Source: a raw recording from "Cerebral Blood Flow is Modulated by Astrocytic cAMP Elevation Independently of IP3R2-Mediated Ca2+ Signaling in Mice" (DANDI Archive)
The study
Astrocytes wrap the brain's blood vessels. The authors ask whether raising astrocyte cAMP changes vessel diameter, and whether this needs calcium release through the IP3 receptor type 2 (IP3R2). bPAC, a bacterial enzyme that makes cAMP under blue light, is expressed in mouse cortical astrocytes by AAV.

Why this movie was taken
It is one of many recordings comparing IP3R2 knockout and wild-type mice. This is a female knockout, 16 weeks, awake; somatosensory cortex from above, one-photon macroscope. Albumin-mScarlet labels plasma, so surface vessels are bright; astrocytes, cAMP and calcium are not shown. Left: fluorescence. Right: smoothed change from the first 14 s, -5% (black) to +5% (white), mid-grey none. Bright lines along both walls mean widening, dark lines narrowing; one bright and one dark wall is movement. Blue light: 14.2-15.2 s; dimming of all vessels then is light leak. Clip 0-89.4 s, an excerpt, 0.6 s per frame (three raw frames averaged). Small sideways shifts were corrected and broad brightness changes divided out; slow, even vessel brightening can come from background bleaching. Scale not recorded; the view may be rotated or mirrored.

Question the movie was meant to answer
In a mouse lacking IP3R2, does vessel width change after the blue-light pulse, and if so where, when and in which direction?

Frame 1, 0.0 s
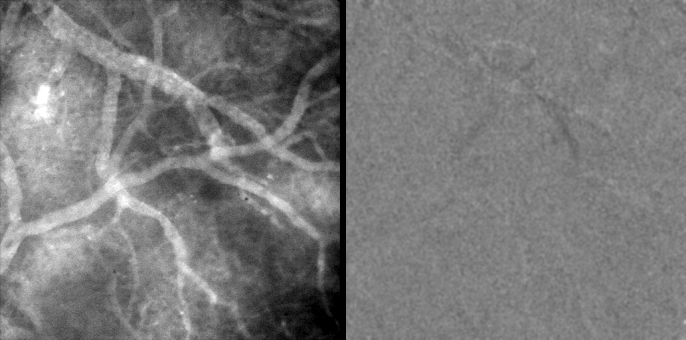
This is the surface vascular network of awake mouse somatosensory cortex. Pial arteries ringed by contractile smooth muscle feed penetrating arterioles, and thinner-walled veins drain the tissue. Albumin-mScarlet fills the plasma, so the branching trunks show the lumen, while smooth muscle and astrocytes go unseen. I cannot yet assign every vessel as artery or vein from shape alone.

Arterial diameter follows smooth-muscle tone, set by pressure, neuronal activity, arousal and signals from the astrocyte endfeet that wrap vessels within the tissue and border the pial surface. Blue light will make bPAC raise astrocyte cAMP. IP3R2 is the main store calcium-release channel in astrocytes, so a width change in this knockout would argue that cAMP can act without it; a flat response would be consistent with a need for it, but would need the wild-type comparison.

At present the network is near its resting tone, 14 s before light: the change map is almost uniformly grey. A faint dark streak near the short branch joining the two large trunks, and a weak pale arc beside the upper trunk, show slight departures from the baseline average. They are probably spontaneous vasomotion or small tissue movement, and set the background against which any response must be judged.

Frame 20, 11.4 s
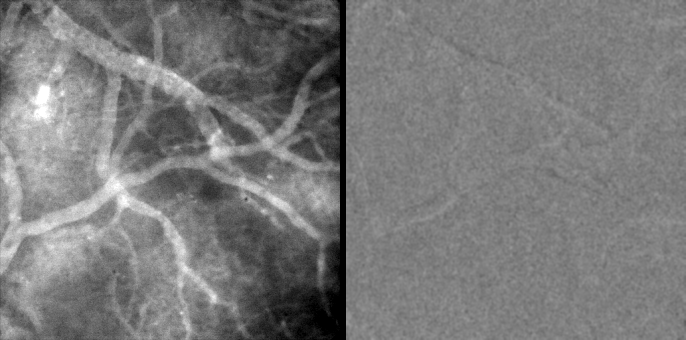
The arteries hold their resting calibre through this pre-light period, apart from small, quick flickers. At 3.0 s thin pale lines mark both walls of the lower trunk, its arch and the lower right branch, a widening of about 3% that is gone by 3.6 s. Otherwise these stretches vary by about 1% from frame to frame and tend to rise and fall together, which fits pulsation or very brief vasomotion along one connected tree. At 11.4 s the large trunks carry weak, opposed pale and dark edges, which fits the cortex shifting slightly under the window instead.

The upper trunk and the short branch leading from it toward the lower trunk behave differently. A band along this path, dark at the start, is pale around 3.6 and 7.8 s and absent at 6.0 s and now. Because it follows the lumen instead of outlining both walls, it probably reflects varying proportions of labelled plasma and unlabelled red cells in the stream. I would therefore correct my earlier reading of the dark streak as vasomotion or movement. A light response must be paired-walled, larger than 3%, and outlast these fluctuations.

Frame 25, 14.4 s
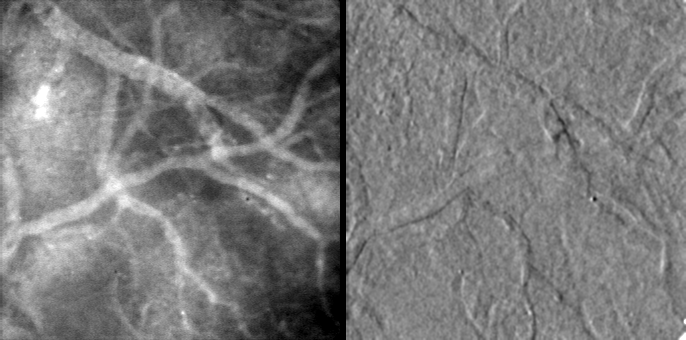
The cortex has moved, perhaps because the mouse stirred or startled at the light, and no vessel has yet clearly changed tone. Until 13.8 s the network stays near baseline; a dark line along one wall of the lower right branch at 12.0 s is gone by 12.6 s. At 14.4 s, just into the blue pulse, opposed pale and dark edges appear together on vessels of every size, including the upper right branch and the thin lower vessels. Smooth muscle would not be expected to act so uniformly within a fraction of a second. The stronger dark streak along the short connecting branch is also ambiguous, because it continues beyond that vessel and light leak lowers vessel contrast now.

bPAC in the astrocytes has probably just begun making cAMP, which is not shown here. Any vascular effect would need time for astrocyte signals to reach smooth muscle, so the test is whether paired wall lines remain once light and movement end.

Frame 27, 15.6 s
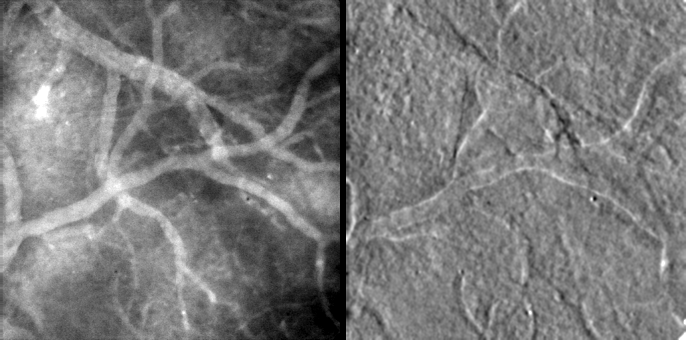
The lower trunk is relaxing, letting its lumen widen. The widening begins at 15.0 s, while the light is on, and by 15.6 s both walls have moved outward along its left part and arch, a gain of about 8-11%. The lower right and oblique branches widen by similar amounts. The upper right branch shifts sideways as the cortex moves, but still widens by about 3%, more than movement alone would give.

The response is selective: the upper trunk stays within about 2% of its resting width, so a focus change or tissue shift, which should affect all these vessels, is an unlikely cause. The widening vessels are probably one arterial tree and the upper trunk a vein; the short branch between them probably passes over or under the artery instead of joining it. The dark streak along the upper trunk outlasts the light, so light leak cannot explain it; it lies where vessel edges have shifted.

Astrocyte cAMP could be acting here without IP3R2. In neurons, a current gated by cAMP peaks within about 1.2 s of a bPAC light flash (PMC8522238), so the early onset does not exclude it. Startle-related neuronal activity, a direct effect of blue light on smooth muscle, or passive stretch from a pressure rise fit equally well. Persistence is the next test.

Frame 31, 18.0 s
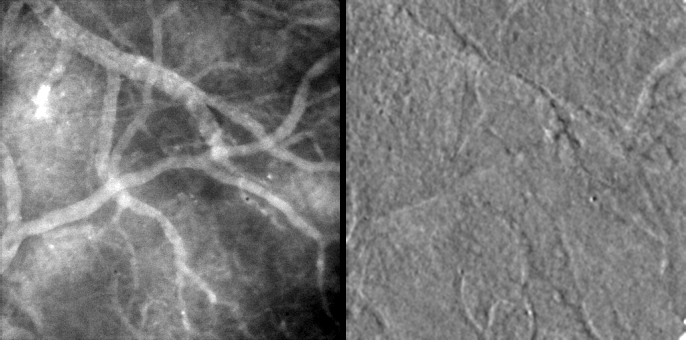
The arterial tree's brief widening has reversed. The lower trunk and its branches stay about 7-8% wider through 16.8 s, are still about 5% wider at 17.4 s and are within about 1% of rest on average at 18.0 s, so they regain resting calibre within about 4 s of light onset. The oblique branch follows the trunk. The upper right branch keeps pale edges, although its width has recovered.

This first change fails the persistence test. In neurons, a current gated by cAMP took about 10 s to fall by half after a brief bPAC flash (PMC8522238), so a widening lasting about 3 s fits a short neuronal, arousal or pressure response, or a direct light effect on smooth muscle, better than sustained astrocyte cAMP. Residual movement is a poor explanation, because the cortex is still displaced at 18.0 s although the arteries have narrowed. A slower response could still follow.

The dark streak mostly follows one wall of the upper trunk and connecting branch, with a pale patch opposite it near the junction, which fits displacement better than true constriction.

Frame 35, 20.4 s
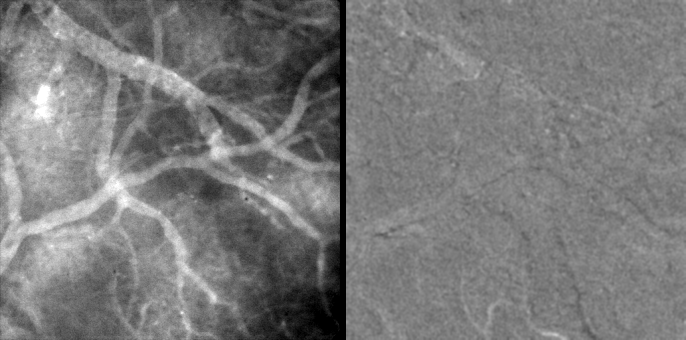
The cortex has settled back toward its resting position, and the arteries are at resting calibre. The dark streak along the upper trunk and connecting branch weakens from 19.2 s and is nearly gone by 20.4 s, along with the grainy mismatch across the surrounding tissue; that shared recovery supports displacement. The upper right branch's pale edge also fades with the tissue shift, so its lingering was mainly movement.

As this clears, the lower trunk carries a faint dark line along the lower wall of its arch and near its left end, with another along the lower right branch. The arterial tree is about 1.5% narrower than at rest, no more than its frame-to-frame flicker before the light. A slight overshoot as smooth muscle regains tone is possible, but a small residual shift or ordinary flicker is as likely. A true constriction about 6 s after light onset would have to deepen, darken both walls and last.

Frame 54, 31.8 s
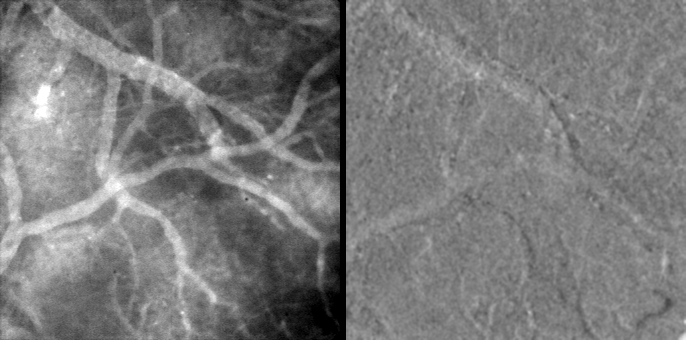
The arterial network has neither widened nor narrowed in a sustained way up to about 17 s after light onset. The possible contraction I raised at 20.4 s does not hold: the dark line along the lower trunk's underside strengthens at 22.2 s, largely disappears by 22.8 s and returns in fragments. At 24.6 and 29.4 s the arch's upper wall darkens too, as the arterial tree narrows by about 2.5%, but each time most of this is gone within one or two frames. From 20 to 31 s the arteries average within 1% of their pre-light width, so smooth muscle tone is close to resting and the flicker resembles that seen before light.

The branch descending from the lower trunk keeps a thin dark edge along part of it through 31.8 s, on one wall only, so slight displacement is as likely as narrowing.

By 31.8 s the cortex has probably shifted again: the connecting branch darkens beside a pale flank, and the upper right branch has opposed edges. The upper trunk's pale interior is better explained by slow brightening than dilation. So far, no clear delayed response to astrocyte cAMP appears in this knockout.

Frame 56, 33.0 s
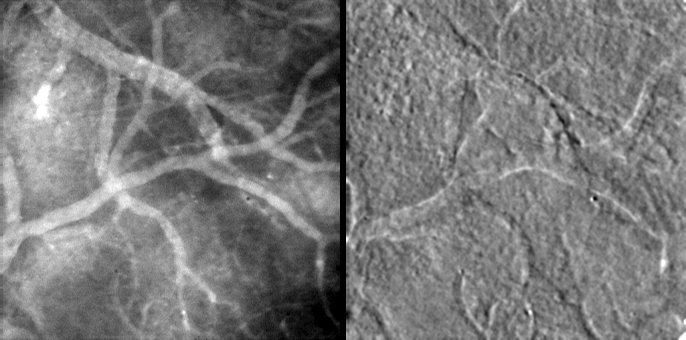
The arterial tree is widening again as the cortex shifts, probably because the mouse has stirred. Between 32.4 and 33.0 s surface texture stands out across the field, the upper right branch has one pale and one dark wall, and the dark streak along the upper trunk and connecting branch deepens.

The lower trunk, its arch and the lower right branch gain about 2% by 32.4 s and 6-7% by 33.0 s. The left part's upper wall and the arch's lower wall move outward most; a single sideways shift could not push neighbouring stretches apart on opposite sides, so smooth muscle is probably relaxing, or a pressure rise is stretching the wall. In other work even brief body movements drive arterial dilation in somatosensory cortex, tied to neuronal activity (PMC8802326). The upper trunk again shows no clear widening, as a vein would be expected to dilate only slowly.

This pattern closely resembles that at 15.6 s but arises about 17 s after the light ended. That weakens my suggestion of a direct light effect at 15.6 s; movement or arousal could account for both. A delayed cAMP effect would need the widening to outlast this movement.

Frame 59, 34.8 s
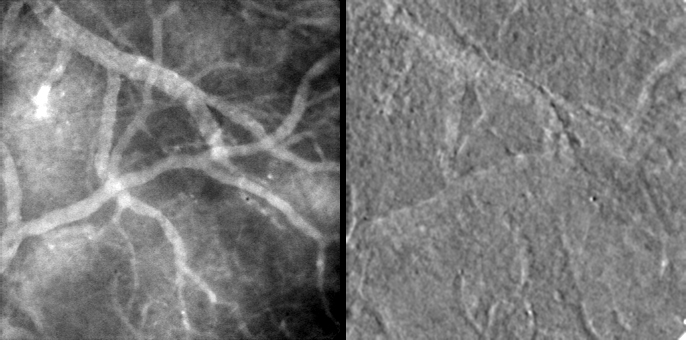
The lower trunk and its branches complete a second brief dilation and return toward resting calibre. Widening peaks at about 8% across the arterial tree at 33.6-34.2 s, reaching 9-11% along the trunk and arch. By 34.2 s both walls of the left part and of the arch lie outside their resting position. The gain falls to about 3% at 34.8 s, leaving a faint upper-wall trace.

A return over about a second is quick, but it is not simply the cortex settling: the upper trunk and connecting branch keep their dark streak and the tissue is still clearly displaced at 34.8 s. A single focus change is also unlikely, because the upper trunk did not broaden with the arteries. A short smooth-muscle relaxation linked to arousal or movement is the best reading, though passive stretch by a brief pressure rise could look the same.

The episode peaks near 34 s, almost 20 s after light, and lasts only about 2-3 s, like the first. No sustained width change is yet visible in this knockout.

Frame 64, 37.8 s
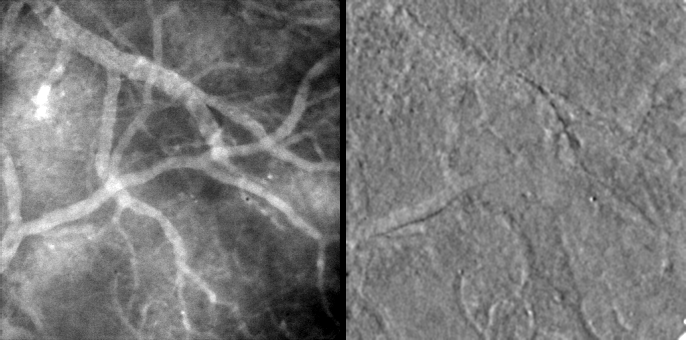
The arteries are back at resting calibre although the cortex stays partly shifted, so the recent widening has ended independently of the displacement. By 35.4 s the arterial tree is within 1% of rest. At 37.8 s a dark line sharpens along the lower wall of the lower trunk's left part, which is about 3% narrower there, and a thin dark line runs along the lower right branch. Across the tree the narrowing averages about 2%, after none at 37.2 s, so it is no larger than the flicker before light. It could be smooth muscle briefly overshooting as it regains tone, or a small shift; nothing marks it as a delayed cAMP effect about 23 s after light.

The upper trunk's pale interior fades partly between 35.4 and 37.2 s but stays brighter than baseline, as does the lower trunk's lumen. A brief plasma or focus change probably rides on slow brightening. The dark streak on the connecting branch remains, so displacement has not cleared. No paired, sustained width change is yet visible in this knockout.

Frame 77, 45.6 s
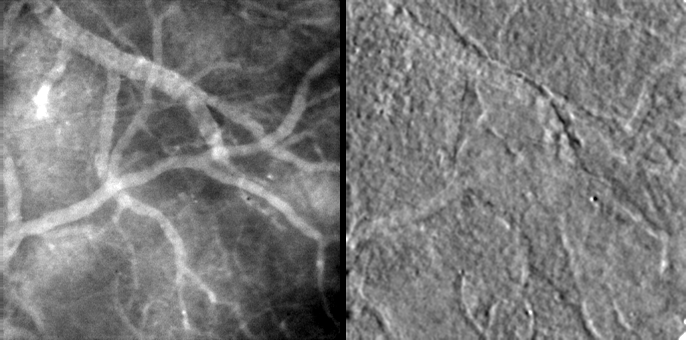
The network stays close to resting tone until 44.4 s, and then the cortex shifts again, probably because the mouse stirred. The lower trunk's dark lower wall fades from 39.0 s and has largely gone by 43.2 s without the opposite wall darkening. That argues against sustained smooth-muscle contraction and fits settling after movement.

At 45.6 s, texture stands out across the tissue, the upper right branch has opposed pale and dark edges, and a tiny speck beside the lower right branch becomes a bright-dark pair. A speck has no tone to change, so displacement explains these edges. Unlike at 15.6 and 33.0 s, the lower trunk shows only a faintly pale lumen, without clear paired wall lines, so movement does not always bring apparent widening.

The connecting branch's dark streak weakens but never clears, probably a lasting offset. The descending branch's one-walled dark edge persists through 44.4 s, then breaks up. About 31 s after light, no sustained cAMP-related width change is evident in this knockout.

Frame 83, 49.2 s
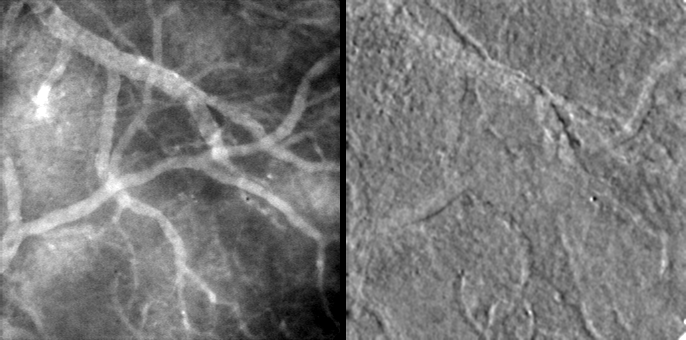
The arterial tree dilates briefly for a third time, more weakly, probably as the mouse stirs. A pale line appears along the lower wall of the arch at 46.8 s and extends down the lower right branch by 47.4 s, when the left part also has a pale upper edge. The tree is then about 5% wider, with the trunk and arch gaining 5-6%. Most of the gain is lost by 48.0 s, and none remains at 49.2 s, when a short dark line marks the lower wall of the left part without a matching dark upper wall, so contraction is not established.

The widening follows the shift at 45.6 s by about 1 s and ends while the cortex is still fully displaced: the surface texture, the speck's bright-dark pair and the connecting branch's dark streak remain strong at 48.0 s and ease only slightly by 49.2 s. Displacement therefore does not explain it. That lag and brevity fit a small arousal- or movement-related relaxation of smooth muscle, or passive stretch, better than astrocyte cAMP more than 30 s after light. No sustained paired-wall change appears about 35 s after light.

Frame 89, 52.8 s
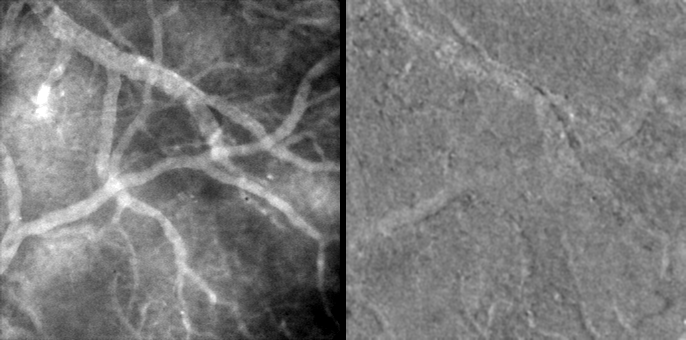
The cortex settles back, and smooth muscle along the lower trunk shows no lasting change in tone. Between 49.8 and 51.0 s the tissue texture and the speck's bright-dark pair largely fade, and the upper right branch loses most of its opposed edges by 51.6 s. The dark lower wall of the lower trunk's left part weakens over the same period, with no matching dark upper wall. This shared recovery favours displacement over contraction. The trunk keeps a faintly pale lumen, which could reflect plasma brightness or focus and does not by itself show widening.

The dark streak beside the connecting branch weakens but persists, mainly along the wall facing the gap next to the upper trunk. I would narrow my earlier "lasting offset" to a local shift or focus change there, because the speck nearly recovers while the streak does not. About 38 s after light onset, this knockout still shows no clear sustained dilation or constriction.

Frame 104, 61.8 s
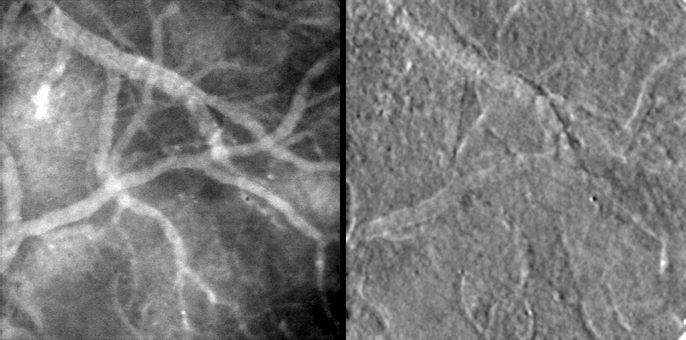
The arteries stay near resting calibre until about 60.6 s, then begin another brief dilation as the cortex shifts, probably with another stir. During the quiet stretch, the lower trunk's left part gains a thin dark lower wall at 54.0 s, which weakens, returns at 58.8 s and has gone by 60.0 s. The whole arterial tree narrows by less than 2% at these moments, as much as it flickered before light, so sustained contraction is not supported. The upper trunk's interior stays pale without paired wall lines, so plasma content, focus or background bleaching remains likelier than dilation.

The dark streak beside the connecting branch nearly clears by 57.6-60.0 s and returns strongly at 61.8 s with tissue texture, the speck's pair and opposed edges on the oblique branches. I would therefore correct my idea of a persisting local offset: it largely follows movement. At 61.8 s the lower trunk and its branches are about 6-7% wider, with both walls of the left part moved outward and no widening of the upper trunk. This again fits brief smooth-muscle relaxation, or a pressure stretch, tied to movement. About 47 s after light onset, no sustained width change is evident in this knockout.

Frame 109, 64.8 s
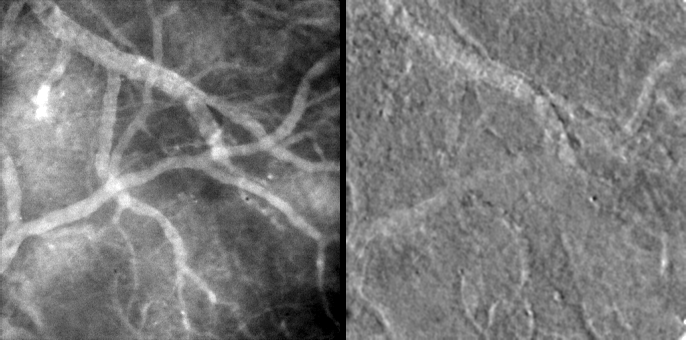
The lower trunk and its branches reach the clearest dilation of this stir and then return to resting calibre. At 62.4 s the trunk's left part and arch are about 9-10% wider, with both walls moved outward. By 63.0 s the widening peaks at about 8% across the arterial tree, with the pale lines strongest along the lower wall of the arch and at the trunk's left end. It is still nearly 7% at 63.6 s, about 3% at 64.2 s and 1% at 64.8 s.

The tissue texture does not follow these changes: it is weaker at 63.0 s, when the arteries are widest, stronger at 63.6 s, and still present at 64.8 s, when the widening has gone. The upper trunk keeps a pale interior but shows no paired wall lines and does not widen. A dilation confined to one tree and timed differently from the tissue shift fits brief relaxation of arterial smooth muscle with arousal or movement, or passive stretch, better than displacement or a focus change.

This is about 48 s after the light, so it needs no cAMP to explain it. About 50 s after light onset, this knockout shows no sustained dilation or constriction.

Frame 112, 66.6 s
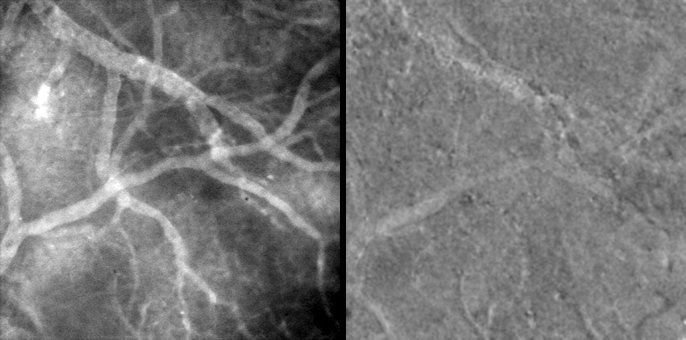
The cortex settles after the stir, and smooth muscle along the lower trunk shows no lasting change in tone. At 65.4 s thin dark lines mark the lower wall of the trunk's left part and the upper right branch, repeating the earlier pale-then-dark sequence. They are largely gone by 66.0 s, as the tissue texture and the speck's bright-dark pair fade too. One-walled darkening that clears within about 0.6 s fits movement recoil better than contraction.

What remains by 66.6 s is an evenly pale lumen along the lower trunk, now continuing over the arch and into the lower right branch, without brighter wall lines. Widening should brighten the walls most, so this probably reflects plasma brightness, focus or slow background bleaching.

The upper trunk's pale interior and the dark streak beside the connecting branch weaken but persist. About 52 s after light onset, this knockout still shows no sustained dilation or constriction.

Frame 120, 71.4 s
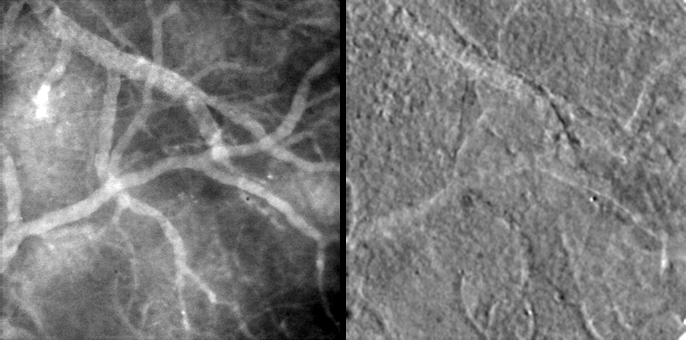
The arteries sit near resting calibre until about 70.8 s, and then begin to widen as the cortex shifts, probably with another stir. In the quiet stretch, thin dark lines mark the lower wall of the lower trunk's left part at 67.2 and 68.4 s and have largely gone by 69.0 s. The arterial tree narrows by only about 2% at these moments, as in its resting flicker, so sustained smooth-muscle contraction is not supported.

By 71.4 s, after building from 70.8 s, tissue texture and the speck's bright-dark pair are strong. The vertical vessel between the two trunks has a dark wall facing the pale wall of its oblique neighbour, and the connecting branch's dark streak deepens; displacement explains these edges. At the same time the arch gains about 4% and the lower right branch about 6%, its lower wall moving outward more than its upper, so slight dilation is probably starting there.

The lower trunk's lumen stays about 1% brighter than at the start, in keeping with slow bleaching of the background. About 57 s after light onset, no sustained width change is evident in this knockout.

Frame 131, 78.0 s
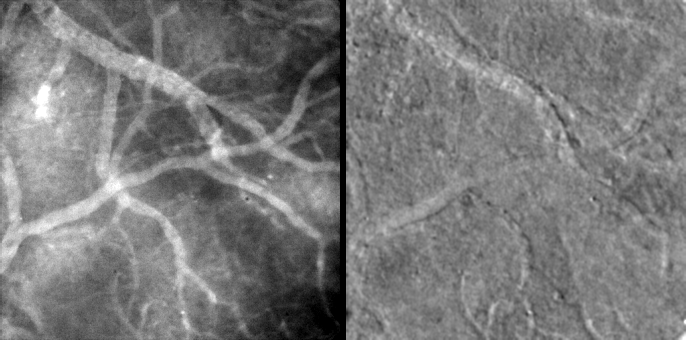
The arterial tree dilates briefly twice as the cortex shifts, settles and shifts again, while smooth muscle shows no lasting change in tone. Widening reaches about 5% at 72.0 s and is nearly gone by 72.6 s. The tissue texture and opposed edges of the vertical vessel and its oblique neighbour fade by 73.8-74.4 s, return strongly at 75.0 s and largely clear by 78.0 s. The arteries are still at resting calibre at 75.0 s, when the shift is greatest, widen by about 4% at 75.6 s with a pale line along the arch and lower right branch, and are back at rest by 76.8 s, while the tissue is still displaced. The widening thus trails the shift by about 0.6 s and ends before it, which fits a brief vascular response to stirring better than displacement.

In the settled frames, a thin dark line marks the lower wall of the lower trunk's left part, clearest at 74.4 s, where the width is only about 2% below rest, so contraction is not supported. The dark streak beside the connecting branch weakens with the speck's pair, as expected of movement. About 64 s after light onset, no sustained width change is evident in this knockout.

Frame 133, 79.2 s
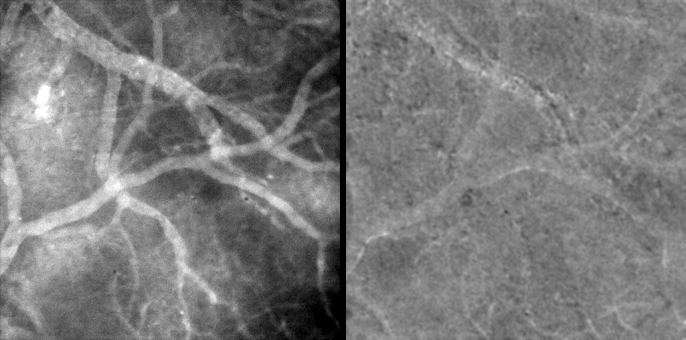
The arterial tree widens slightly, by about 3% at 79.2 s, no more than its brief flicker before the light. Its arch becomes faintly pale at 78.6 s without any measurable widening, and by 79.2 s a thin pale line runs along the arch's lower wall and reappears at the trunk's left end. The upper right branch gains a pale lower edge, and the lower right branch a faintly pale lumen. All these stretches widen together, so the change is probably vascular, but it rises within one frame and is too small to separate from pulsation or quick vasomotion.

Meanwhile the tissue texture, the speck's bright-dark pair and the connecting branch's dark streak all weaken, so the cortex is settling and displacement is not what drives this pale line. At the trunk's left end the wall opposite the pale one dims slightly, so there the line owes more to a small local shift.

About 65 s after light onset, this is smaller than the earlier brief dilations, some of which came well after the pulse, so it is not evidence for a cAMP effect unless it lasts.

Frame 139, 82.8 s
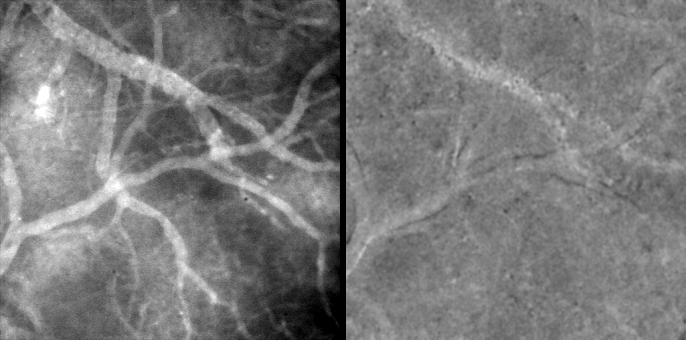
The arterial tree narrows briefly, by about 3% at 82.8 s, after the slight widening at 79.2 s failed to last. The pale line under the arch weakens by 79.8-80.4 s and returns only faintly afterward. From 82.2 s a dark line forms along the arch's upper wall. By 82.8 s it has sharpened, and dark lines also mark the lower wall of the trunk's left part and the lower right branch, around a still pale lumen.

Dark edges on opposite sides of neighbouring stretches, and narrowing of the upper right and oblique branches by a similar amount, mean that the calibre itself dips, though the arch has also moved slightly as a whole. The change takes one frame and only slightly exceeds the flicker at rest, so pulsation or quick vasomotion is as likely as a smooth-muscle contraction. The connecting branch's dark streak largely clears, so the cortex is close to its resting position.

About 69 s after light onset, this is at most a weak late candidate for constriction, and astrocyte cAMP cannot be inferred unless the narrowing persists.

